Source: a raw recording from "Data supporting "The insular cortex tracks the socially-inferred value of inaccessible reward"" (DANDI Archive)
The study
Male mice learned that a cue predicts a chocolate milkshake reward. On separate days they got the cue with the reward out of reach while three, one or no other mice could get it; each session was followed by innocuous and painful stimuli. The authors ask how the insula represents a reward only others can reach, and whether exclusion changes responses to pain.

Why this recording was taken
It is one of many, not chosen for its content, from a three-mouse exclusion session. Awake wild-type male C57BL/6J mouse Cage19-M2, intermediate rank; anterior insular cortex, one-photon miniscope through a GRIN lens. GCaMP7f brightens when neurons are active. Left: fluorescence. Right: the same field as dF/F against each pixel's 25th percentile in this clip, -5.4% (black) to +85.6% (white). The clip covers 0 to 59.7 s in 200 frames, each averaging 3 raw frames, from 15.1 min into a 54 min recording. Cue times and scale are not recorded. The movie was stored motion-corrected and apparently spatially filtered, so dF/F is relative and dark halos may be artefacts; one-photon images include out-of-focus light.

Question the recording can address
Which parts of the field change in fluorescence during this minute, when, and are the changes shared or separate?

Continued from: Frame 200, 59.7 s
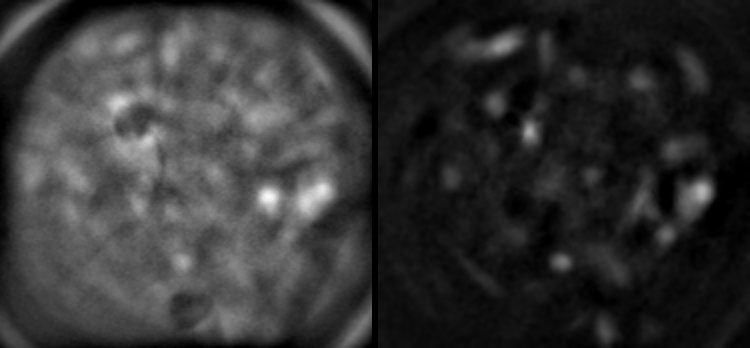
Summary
Anterior insular neurons integrate taste, visceral, pain and social inputs; spiking admits calcium, which brightens GCaMP7f. Over this minute the population did not fire as one. Small, scattered groups took turns, usually rising over one to four seconds and then fading slowly.

Early activity passed from an upper-right source (0 s) through a neuron beside the dark round structure (8 s) to a broad source above the right-hand pair (about 11 to 15 s), then to the cell beside the lower dark structure (15 to 22 s). Two overlapping neurons at the dark round structure then led in turn, the first from about 23 s and the second from about 30 to 39 s, with neurons between the right-hand pair briefly matching them near 28 s. Activity next moved right of centre, to the lower lobe of the pair and to the left edge (37 to 47 s). A lower-right rim neuron led from 51 s, and a source beyond the pair was strongest at the end.

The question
The movie answers this partly. Changes are local and mostly separate: the most elevated sites differ at 0, 16, 35, 45 and 59.7 s, while over 90% of the field stays within 10% of baseline. Sharing is not demonstrated. Rises sometimes cluster, most densely near 42 s, but clusters this large are expected if each cell keeps its own timing; a volley of about eight cells would usually have stood out, smaller ones might not. Motion contributes little, since the field drifts by only a few hundredths of a cell's width. The filtered field's mean brightness is almost constant, so field-wide changes may have been removed. Dips below baseline mostly mark cells at rest or halos. A clip from the same mouse's tone-only session shows a similar scattered pattern. Without cue times, no event can be tied to the inaccessible reward, and single clips cannot show an effect of exclusion.

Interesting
1. Almost every cell fades slowly, typically halving in about 4 to 6 s, and clips from the tone-only session and another mouse are similar. GCaMP7f can halve in under 0.3 s in fly neurons (PMC10060165). Slow calcium clearance, heavy sensor loading or prolonged firing could explain this. I am confident of the slowness, not its cause; recording spikes with calcium imaging would test it. Until then, rises are better evidence of firing than fades.

2. What looks like one neuron active for 15 s at the dark round structure is probably two. The rise at 20 to 25 s is centred on the rim, and those ending at 31 and 35 s lie most of a cell's width further inside. If the structure is a vessel, the second cell may lie over it. I am fairly confident of two sources, less of the anatomy. Source extraction from unfiltered data and a vascular dye would help.

3. The usually bright inner pair member rises repeatedly, at about 15 to 18, 38 to 40, 42 to 44 and 49 to 52 s, falling slowly between. It is better read as a cell that bursts often than as a tonic cell that pauses, because the falls are gradual and the rises abrupt. Its type is unknown; cell-type labelling could test whether such cells are pyramidal neurons or interneurons.

